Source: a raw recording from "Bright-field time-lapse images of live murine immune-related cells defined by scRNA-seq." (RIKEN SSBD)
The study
Single live mouse cells were filmed in bright field (Nikon Ti2-E inverted microscope, 20x objective), then isolated with an automated cell picker and profiled by single-cell RNA sequencing, which gave each cell its type. One set covers three cell lines; the other covers primary peripheral blood mononuclear cells (CD4+ T, CD8+ T and B cells).

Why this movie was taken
It is one of many recordings in a collection pairing the live appearance of single cells with a sequencing-defined type, and was not chosen for any event. It shows one primary CD8+ T cell; no treatment, stimulus or control is recorded, and medium, temperature and substrate are unknown. Greyscale is transmitted light in one focal plane; brightness is optical contrast that depends on focus, not a reporter. 30 frames, 1 min apart, 0 to 29 min. The field is 32 x 32 µm, enlarged 4x (0.08 µm per pixel as shown; original 0.32 µm), with fixed contrast and no frames dropped or averaged. The crop appears re-centred on the cell in each frame (inferred), so travel across the dish cannot be read. Any other cell in view is of unknown type.

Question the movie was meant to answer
What do the shape, outline and internal texture of this cell look like over 29 min, and do they change?

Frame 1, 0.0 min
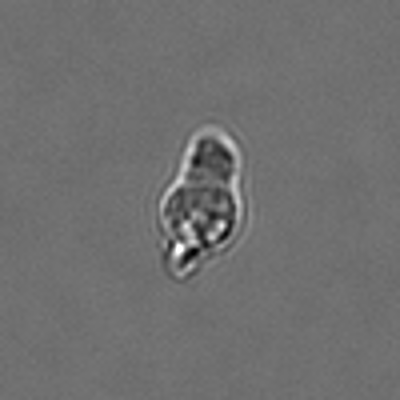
This CD8+ T cell is polarised rather than resting as a sphere. It is about 12 µm long and 6-7 µm across its widest part, with three regions in line: a smooth, rounded lobe, a broader body and a small, highly refractile knob. In other work, crawling T cells have a "hand-mirror" shape: a broad, ruffling leading edge, a rounded body holding the nucleus, and a narrowed zone leading to a trailing uropod about 3-5 µm long and 3 µm wide (PMC2276041).

By that model, the smooth lobe behind its waist could be the uropod, the wide body probably holds the nucleus, and the granular, knobbed end would be the leading edge, with folds and ruffles giving the contrast. The reverse is also possible: the lobe could be a leading protrusion or bleb and the knob a uropod with organelles packed beside it. The waist could be a contractile ring of cortex or the edge of the nucleus. Early damage or attached debris could explain parts of this outline.

The recording asks whether this shape is maintained or remodelled over 29 min without a recorded stimulus. One frame cannot show which end leads.

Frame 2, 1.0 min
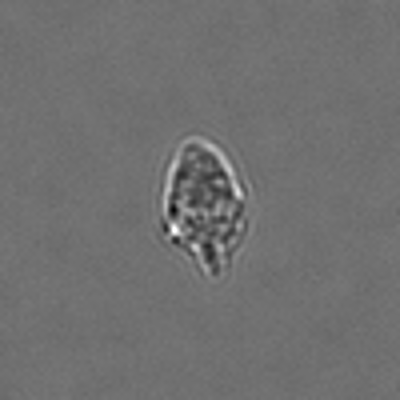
The T cell has remodelled its whole outline within a minute while keeping the same long axis, and it has moved about its own length. Static background texture slipped past it by about 13 µm, so the cell advanced with its granular, tailed end foremost and the smooth end trailing. Crawling with the lobe as uropod explains this most simply, though fluid could also carry the cell.

The waist is gone: lobe and body now form one smooth taper that widens toward the leading side, with length falling from about 12 to 11 µm and maximum width little changed. Such a fast, coordinated change favours an active actomyosin cortex over a fixed deformity. The uropod was probably drawn into the body as a cortical ring relaxed; a retracting bleb would also fit.

The leading margin now carries a narrower, less refractile projection at a different place, while a bright spot sits on one flank. The old knob may have swung round and thinned, or a new leading projection may have formed; one-minute sampling cannot separate these. Texture remains coarser toward this end, consistent with ruffles and folded membrane.

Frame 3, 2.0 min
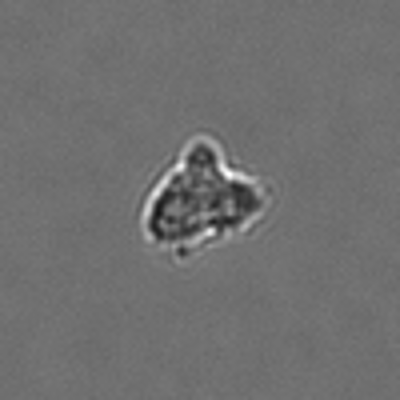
The T cell has spread into a wide fan while still advancing, about 12 µm in this minute, with its smooth lobe trailing. Its body broadened from about 6.5 to 10 µm, while overall length shortened to about 10 µm, and one flank extends into a blunt point. Probably actin-driven protrusion widens the leading side as the cortex pulls the rear in. In other work, CD8+ T cells moving through collagen repeatedly widen the front while retracting the uropod, then extend forward (PMC9090490). The pointed flank may be a rival side protrusion, but no new heading is settled here.

A waist has returned in front of the lobe, which is about 3 µm wide, so the cell can form this constriction repeatedly. That is the width of a uropod and too narrow for an undeformed nucleus, which probably lies in the body. A trailing bleb remains possible.

The straight leading projection is gone; a short, thin remnant lies along the leading margin, consistent with retraction or folding. Individual leading projections are thus short-lived, although the same end still leads.

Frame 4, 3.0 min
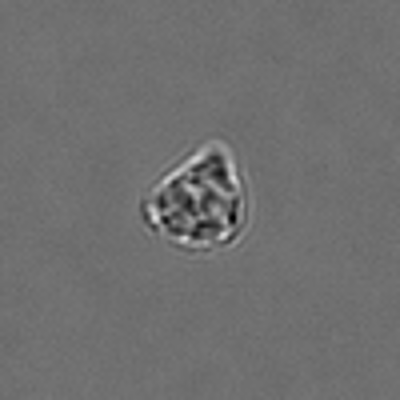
The T cell has compacted into a teardrop, about 7.5-8 µm wide and 8.5-9 µm long, while covering about 13 µm with its broad, rounded end leading and its tapered end trailing. The pointed flank has retracted, and the waist has vanished for a second time as the narrow lobe merged into a smooth taper. Probably cortical contraction withdrew the flank and shortened the uropod into the body. Continued travel makes simple rounding-up between bouts of movement unlikely, although a carried or rolling cell could look similar.

No distinct projection remains at the leading margin; small refractile bumps dot it instead. They could be ruffles, remnants of the earlier projection, membrane folds gathered as the cell shortened, or small blebs.

Coarse, patchy texture now fills most of the cell instead of concentrating toward the leading end. Organelles or surface folds may have redistributed, but a change in cell height or focus could also produce this, so it is not evidence of damage.

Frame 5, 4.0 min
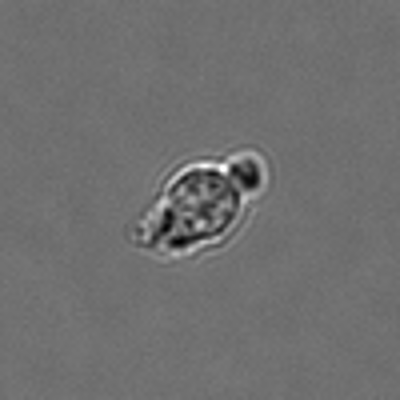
The T cell has re-extended from its compact teardrop to about 12 µm long, with a round lobe about 3 µm wide trailing and a tapered, granular projection leading. It covered about 12 µm, and its path veered roughly 25° toward the side to which this projection points. Path and long axis tilted the same way, which favours steering over simple rolling, and compaction did not stop its advance.

A waist has formed for the third time, now with a sharply outlined, nearly circular body about 5.5-6 µm wide ahead of it. That is a plausible size for a mouse T cell nucleus, so the nucleus probably sits in the body, separated by a constricted neck from a smooth uropod. In other work, the uropod joins the nucleus-bearing body through just such a narrowed zone (PMC2276041). A pressure-driven bleb at the rear would look similar.

The granular projection extends from the margin that carried bumps, suggesting that ruffles and folded membrane there were drawn out into a new leading protrusion. Both ends are thus repeatedly dismantled and rebuilt.

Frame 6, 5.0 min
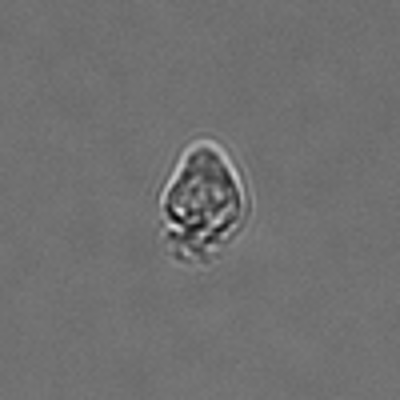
The T cell has drawn in its round lobe and closed up into a cone about 10 µm long and 6.5 µm wide, with its axis swung back by roughly 50-60° to near its earlier heading. It covered about 11 µm with the broad, fringed end leading. Its path bent back by only about 10°, so the body axis swings further than the cell actually turns. The third waist has disappeared: the trailing taper now widens smoothly into the body, and the sharp circular outline is no longer distinct. Probably the cortical ring relaxed and the uropod was drawn in; retraction of a bleb remains possible.

The leading margin carries coarse ridges and a short, ragged fringe in place of the tapered projection. This could be a thin, ruffling lamella with folds behind it, although part of this edge may simply lie out of focus.

Lobed and tapered forms have now alternated three times, hinting at a cycle near 2 min. Migrating CD8+ T cells in collagen cycle their shape about every 100 s (PMC9090490), but one-minute sampling could hide faster changes.

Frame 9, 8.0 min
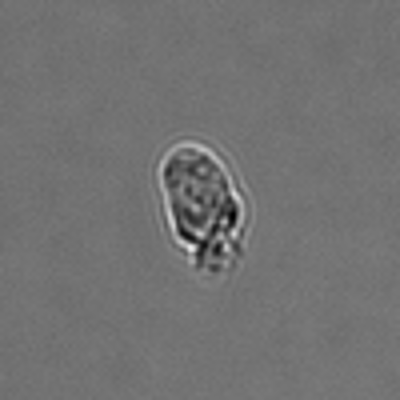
The T cell went through another round of necking and release while advancing about 32 µm in 3 min, granular end first. It ends about 11 µm long with a broad, rounded rear and a narrower, granular projection off one leading flank. The 5 min cone first became a blunt trailing lobe with a shallow shoulder. By 7 min it had a lobe about 3 µm wide behind a sharp waist, with a rounded body and no leading fringe. A minute later the waist was gone and the rear had widened to about 5 µm.

This widening probably reflects the uropod being reabsorbed into the body as the ring relaxed. The smooth oval behind a dark curved boundary may be nucleus lying far back in the cell, with ruffles and folded membrane ahead of it, but nothing is labelled.

The path stayed within about 15° of one heading, so polarity is persistent through these changes of outline. The sharp waist took three minutes to return, so the suggested 2 min cycle now looks irregular.

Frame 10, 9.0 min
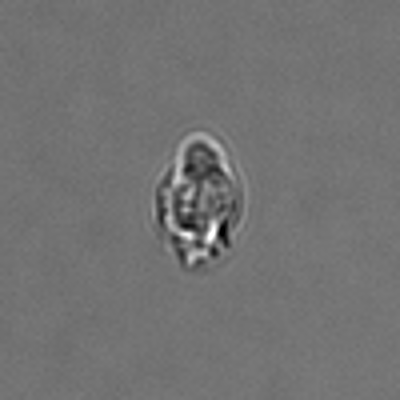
The T cell has rebuilt a narrower trailing lobe, about 4 µm wide, while covering about 11 µm; its body stays roughly 6-7 µm wide and its length falls slightly to just over 10 µm. A dark band crosses the lobe's base, but the sides slope into shoulders without a sharp waist, so this is probably a uropod re-forming behind a weak cortical constriction. The smooth oval seen a minute ago is no longer distinct, leaving the nucleus's position unconfirmed.

A new feature is a bright contour running from the lobe down one flank and around the leading side, with fainter material outside it on both flanks. The cell may be spreading thin lamellar veils or membrane folds around a thicker core, as migrating T cells can on adhesive surfaces. A tilted cell with parts at different focal heights would look similar.

The ragged, granular leading projection persists and now lies nearly opposite the lobe. The long axis swung only about 20° and the path hardly turned, so polarity has held.

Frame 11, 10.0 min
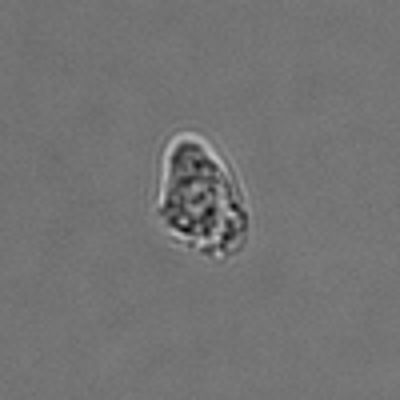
The T cell has merged its lobe and shoulders into one smooth, tapered rear, shortening slightly to about 10 µm while it advanced about 9 µm and the granular material gathered toward one leading corner. The cortex has probably relaxed at the lobe's base, letting the uropod widen into the body. A dark curved band still crosses the cell about 3.5 µm from the trailing tip, with a roughly round, mottled region ahead of it. This may be the rear edge of the nucleus, which would then have stayed in the body throughout.

The faint outer material has disappeared from one flank and remains only as a thin contour on the other. Any veils were therefore short-lived, although a cell settling back into a single focal plane would look similar.

The ragged leading projection has drawn up into a compact, granular knob on the leading flank. Contraction or folding has probably gathered this protrusion sideways rather than abolished it. The cell keeps its general heading, so polarity again outlasts the changes in outline.

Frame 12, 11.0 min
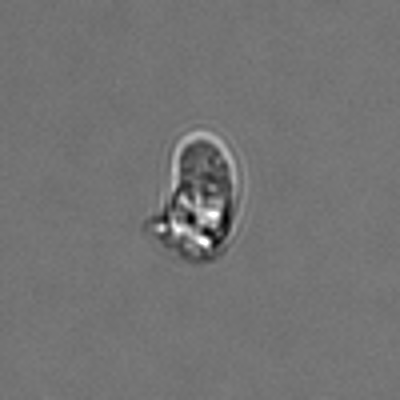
The T cell has streamlined into a capsule, narrowing from about 6.5 to 5 µm along its trailing half while its length stays near 10 µm and it advances about 8 µm. Its contents have also sorted more sharply along its axis. The rear is now rounded, smooth and finely textured for about 4 µm, while strongly refractile patches and ridges fill the leading half. Ruffles and folds have probably piled up over the leading side as the flanks drew in, although a taller or refocused front would also raise this contrast. In other work, organelles such as endo-lysosomes gather in the uropod (PMC13503823), so the bright patches need not be organelles.

The granular knob is gone from its former flank, and a small refractile one projects about 2 µm from the opposite flank. A leading protrusion may have switched sides, or the cell may have rolled about its long axis. These protrusions are thus less stable than the smooth rear.

The curved band has broken into patches at a similar depth, so the nucleus's position is again unclear.

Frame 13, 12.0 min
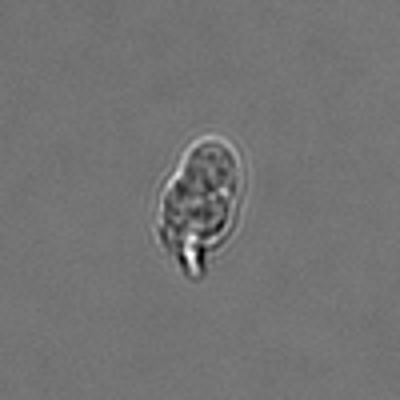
The T cell has extended a distinct leading projection, a refractile stalk about 3 µm long and 2 µm wide lying roughly opposite the smooth rear, while advancing about 11 µm. The bright ridges that filled the leading half a minute ago are gone, leaving fine mottling through the body and strong contrast mainly in the stalk. Folded membrane there has probably straightened out into a narrow pseudopod, which also suggests that the ridges lay over or under the body rather than inside it. Cell rotation or a focus change could also clear the body's texture.

The small flank knob has disappeared, with only a faint fringe on that side; it may have swung round to become this stalk or been absorbed separately.

The cell lengthened to 11-12 µm and widened slightly. A shallow notch on one flank now separates the rounded rear from a broader body, suggesting a weak or one-sided cortical constriction. The dark arc along the body's leading side could be the nuclear edge, but could equally be the cell margin. The heading is unchanged.

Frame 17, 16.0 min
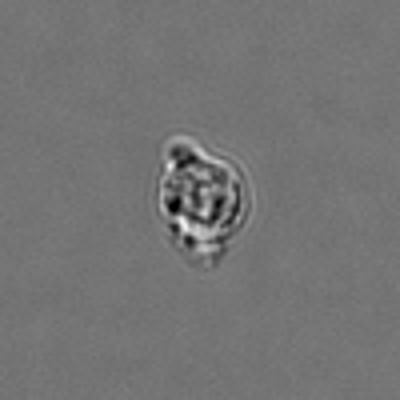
The T cell went through two rounds of compaction and re-extension while travelling about 43 µm in 4 min. By 13 min it had shrunk from 11-12 µm to an oval about 8.5 µm long with no distinct projection. It reached 11-12 µm at 14 min with a narrow, necked trailing lobe and a curled leading projection, compacted again at 15 min, and is now about 10-10.5 µm long. This brings back the idea of a cycle near 2 min, although one-minute sampling could disguise faster changes.

Whole-cell cortical contraction probably draws in both ends, then renewed leading protrusion and a re-formed uropod restore the axis. Folding or tilting out of view could also hide either end.

The current trailing lobe, about 3 µm wide, sits off-centre, on the other side from the bump at 15 min, and the path has veered about 20° toward the opposite side. The uropod has probably swung as the cell steered, though it may have rolled. A round, mottled region about 5 µm across lies ahead of it, consistent with a nucleus in the body. The leading projection is broader and fainter than the 12 min stalk, so it is still being remodelled.

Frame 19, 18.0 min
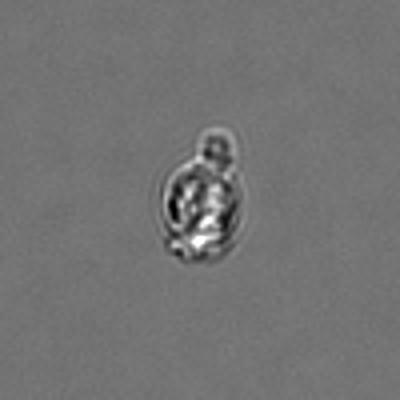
The T cell went through a third compaction and re-extension in a row, but this time it re-extended its trailing lobe without rebuilding a free leading projection. It covered about 24 µm in these 2 min. At 17 min it was a blunt cone about 9 µm long, the off-centre lobe merged into a central taper. A minute later the lobe stood out again, about 3 µm long and slightly under 3 µm wide, sharply necked, on the opposite side of the rear. The two ends therefore need not lengthen together.

The body stays about 6 µm wide, so the nucleus probably remains there while a cortical ring pinches a uropod off behind it, though a rear bleb would look similar. As the lobe changed sides, the path swung back by about 20°, as expected if the uropod trails behind a front that steers from side to side; rolling alone would not bend the path.

The leading projection has shortened into bright patches and a small flank knob, probably folded membrane; tilt or focus may contribute. Compaction at 13, 15 and 17 min fits a 2 min rhythm, but that is the limit of one-minute sampling.

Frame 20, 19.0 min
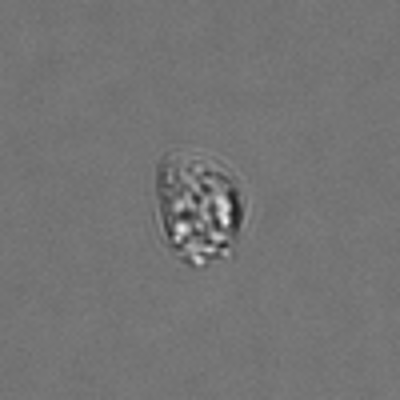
The T cell has lost its necked trailing lobe and now has one broad, sloping rear, shortening from about 11 to 9 µm while staying about 6.5 µm wide and advancing about 12 µm. The uropod was probably drawn back into the body as its neck relaxed. The rear now reaches furthest on the flank away from that lobe, so the trailing side may again have shifted, although rolling would look similar.

The rear margin has a faint edge and low contrast over its outer 1-2 µm, unlike the sharply rimmed lobe. The uropod may have lifted or tilted out of focus instead of being fully reabsorbed; a thin sheet of membrane would also look faint, but a lamella is less likely at the trailing end.

The bright patches at the leading side have given way to coarse granules through most of the body, and the flank knob is gone, leaving small bumps at a narrower leading margin. Folded membrane has probably rearranged, or focus has changed. This shortening is as strong as that at 17 min and continues the alternation at 13, 15 and 17 min.

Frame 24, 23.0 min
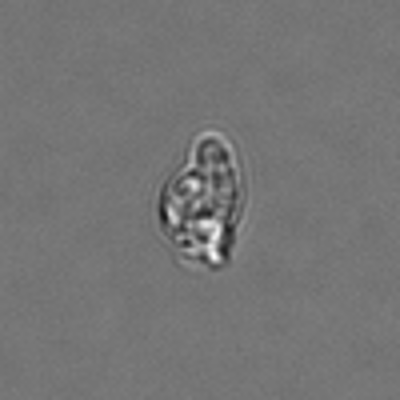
The T cell ran through one more full round of necking and release, then began a second, lopsided release, while travelling about 39 µm in 4 min in a nearly straight line. At 20 min it had a rounded trailing lobe nearly 4 µm wide behind a sharp neck. By 21 min this had merged into a bullet-shaped rear, and at 22 min a narrower lobe stood out again. The lobe persists now with a notch on only one side; its other edge runs straight into the body. Probably the constricting cortex relaxed unevenly, letting the uropod merge alongside an off-centre nucleus, though tilt could also hide one shoulder. Length alternated between about 10 and 11 µm, so necking need not involve strong whole-cell compaction.

The leading margin changed from a ragged edge to a ridged band, then a short oblique projection, and now a bright fold near the opposite flank. Leading protrusions thus turn over every minute, while the smooth end keeps trailing.

The sloping rear at 19 min gave way to a roughly central lobe, so the sideways shift there did not last.

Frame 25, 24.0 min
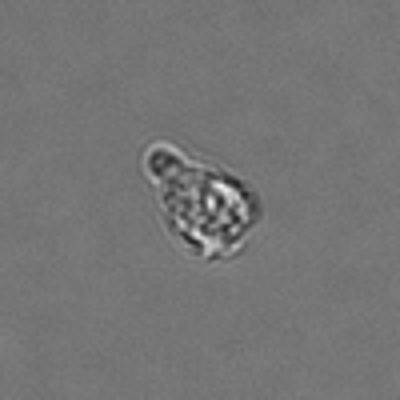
The T cell has swung its trailing lobe sharply to one side, tilting its axis by about 45-50°, while its advance slowed to about 6 µm, the shortest step so far. The path itself bent only about 20° the other way, toward the side opposite the lobe. The rear has therefore swung far more than the cell has turned. Length stays near 10.5-11 µm and width near 6.5 µm. The lobe, now about 3 µm wide, slopes into shoulders on both sides; the cortex has probably constricted again around the displaced uropod, so the lopsided release at 23 min was not completed as a smooth rear by this sample.

A small bright stub remains on the leading side near its former position, now off the new axis. If it is the same fold, the leading side held its place while the uropod moved, which argues against the whole cell turning rigidly. The bright fold could instead have moved into the new flank band, so rolling remains possible.

The leading side is broad and angular with a faint outer lip, perhaps thin membrane or a tilted margin. In other work, crawling T cells sometimes test routes before committing (PMC9090490); this slow, wide-fronted moment could be such a hesitation.

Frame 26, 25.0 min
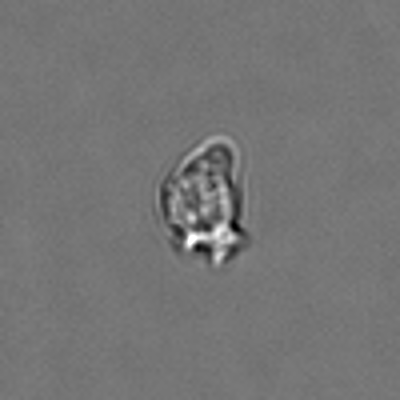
The T cell has swung its axis back by roughly 50°, close to the earlier heading, and sped up to about 9 µm in this minute. The sloping-shouldered lobe is gone, and a smooth, unnecked rear now reaches furthest on the opposite flank, with a long slope where that lobe had been. Probably the displaced uropod was absorbed as its neck relaxed while the rear re-formed beside it. The path also returned to its earlier direction, so the 24 min change was a brief rear swing and slowing rather than committed steering.

The leading side has gathered into a strongly refractile transverse ridge about 4-5 µm long, with a stub of 1.5-2 µm and a pointed corner, while the bright patches along the former flank have faded. This is probably folded membrane and renewed protrusion along the leading margin, though focus could add contrast. Because the stub stays roughly where it was relative to the body while the lobe swings, a uropod pivoting behind a steadier leading side gains some support; rolling remains possible. Length fell by about 1 µm, a modest compaction.

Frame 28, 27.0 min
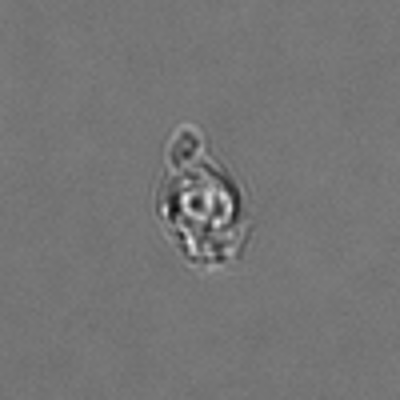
The T cell released and then re-formed its neck while advancing about 20 µm in 2 min, shifting its trailing lobe back toward the flank where the 24 min lobe stood. By 26 min it was a smooth, nearly symmetrical egg about 10-10.5 µm long, its rear recentred. A minute later it had a sharply necked lobe about 2.7 µm wide and 3.5 µm long, the size of a uropod, on a body still about 6-6.5 µm wide. A cortical ring probably narrowed the rear again while the nucleus stayed ahead of it, though a rear bleb remains possible. The path veered slightly toward the side opposite the lobe, so the rear swing again accompanies a change of heading, but this time without marked slowing.

The leading ridge and stub first became an oblique fold, then a broad, granular margin with a thin outer line on one flank. Folded membrane has probably spread at the leading edge, perhaps into a thin veil.

A bright ring about 2.5 µm across with a dark centre now stands out in the body. It could be a vesicle, nuclear folding or a surface dimple, but focus can also create such rings, so it identifies no organelle.

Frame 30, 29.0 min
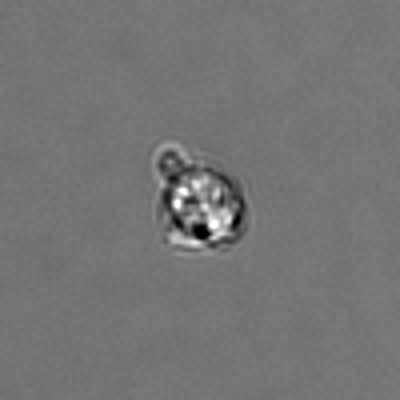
The T cell went through another full release and re-necking while moving about 17 µm in 2 min, ending more compact than before. At 28 min it was a slim capsule with a broad rear about 4 µm wide, only a shallow waist and a refractile projection about 2.5 µm long on the leading flank, pointing to the side toward which the path had bent. It arose where the thin outer line lay, so the line may have been the start of this protrusion or a fold seen obliquely.

By 29 min the cell had drawn up into a nearly round body about 6.5 µm wide, with a sharply necked trailing lobe only 2-2.5 µm across. Cortical contraction probably rounded the body around the nucleus and pinched the uropod. The leading projection has gone, leaving a bright crescent at the leading margin. Strong mottling and a dark spot fit a taller cell, but focus could produce both. The 27 min ring did not persist, so a stable vesicle is unlikely.

Over 29 min the cell travelled about 300 µm in a nearly straight line, near 10 µm/min, with the granular pole leading and the lobe trailing, and without lasting rounding-up. This fits amoeboid crawling; drift in moving fluid is not excluded.

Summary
This CD8+ T cell stayed polarised and rebuilt its outline nearly every minute while travelling. Static background texture slips past it in every interval, giving about 10 µm/min and about 300 µm in 29 min along a nearly straight path. The granular, ragged pole led; the smooth lobe trailed. The lobe is therefore probably a uropod, not a front: in other work the T cell uropod is 3-5 µm long and about 3 µm wide, joined by a narrowed zone to the nucleus-bearing body (PMC2276041). Probably an actomyosin ring narrows this zone, then relaxes and lobe and body merge. Lobed forms, sharply necked or with sloping shoulders, appeared at 0, 2, 4, 7, 9, 14, 16, 18, 20, 22-24, 27 and 29 min, with smooth cones or capsules between them, such as at 5 and 11 min. Length ranged from about 8.5 to 12 µm, with compaction clearest at 3, 13, 15, 17 and 19 min.

The leading pole, with coarse folds, fringes and short stalks that are probably ruffles and protrusions, was remodelled every minute. The lobe swung widely at 4 and 24 min, but the path turned only about 20-25°; at 24 min the cell also made its slowest step, about 6 µm. At 29 min it had a nearly round body, a small necked lobe and a bright leading crescent.

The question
Shape and outline are answered clearly: both change continually. The cell alternates between a trailing lobe with a rounded body (0, 23, 29 min) and a smooth taper or capsule (5, 11 min), returning to similar forms rather than drifting steadily toward one. The final compact shape lasts only one frame, so its persistence is unknown.

Internal texture is answered partly. The trailing end is usually finer, and coarse, refractile material often gathers at the leading end, most plainly at 11 min, but mottling fills the body at 29 min. Focus, cell height and rolling can alter this contrast, so neither the nucleus nor organelles can be identified. Other cells in the collection range from round throughout to strongly deforming, so one cell cannot define how CD8+ T cells look.

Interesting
First, was the travel self-driven? The speed fits naive T cells crawling on ICAM-1 with chemokine, about 14 µm/min when adherent and 6 µm/min when not (PMC10562802), and the long axis followed small bends in the path, which favours crawling. However, the path is unusually straight for a cell with no recorded stimulus, and a round cell elsewhere in the collection also drifted in one direction, so flow is not excluded. Inert beads in the same field would separate these.

Second, length rose and fell on alternate minutes from 12 to 26 min. Migrating CD8+ T cells in collagen cycle about every 100 s, retracting the uropod as the front widens and then extending forward (PMC9090490). The alternation is clear but its period is not, because it sits at the sampling limit. Filming every 2-5 s with labelled actin and myosin II, with and without blebbistatin (using a photostable form), would test it.

Third, the body often stays 5.5-6.5 µm wide while the lobe is only 2-4 µm, suggesting that the nucleus usually stays ahead of the neck. Confidence that the lobe is a uropod is moderate, since a rear bleb could look similar. Uropod markers such as CD44 or phosphorylated ERM with a live DNA dye would show which occurs.

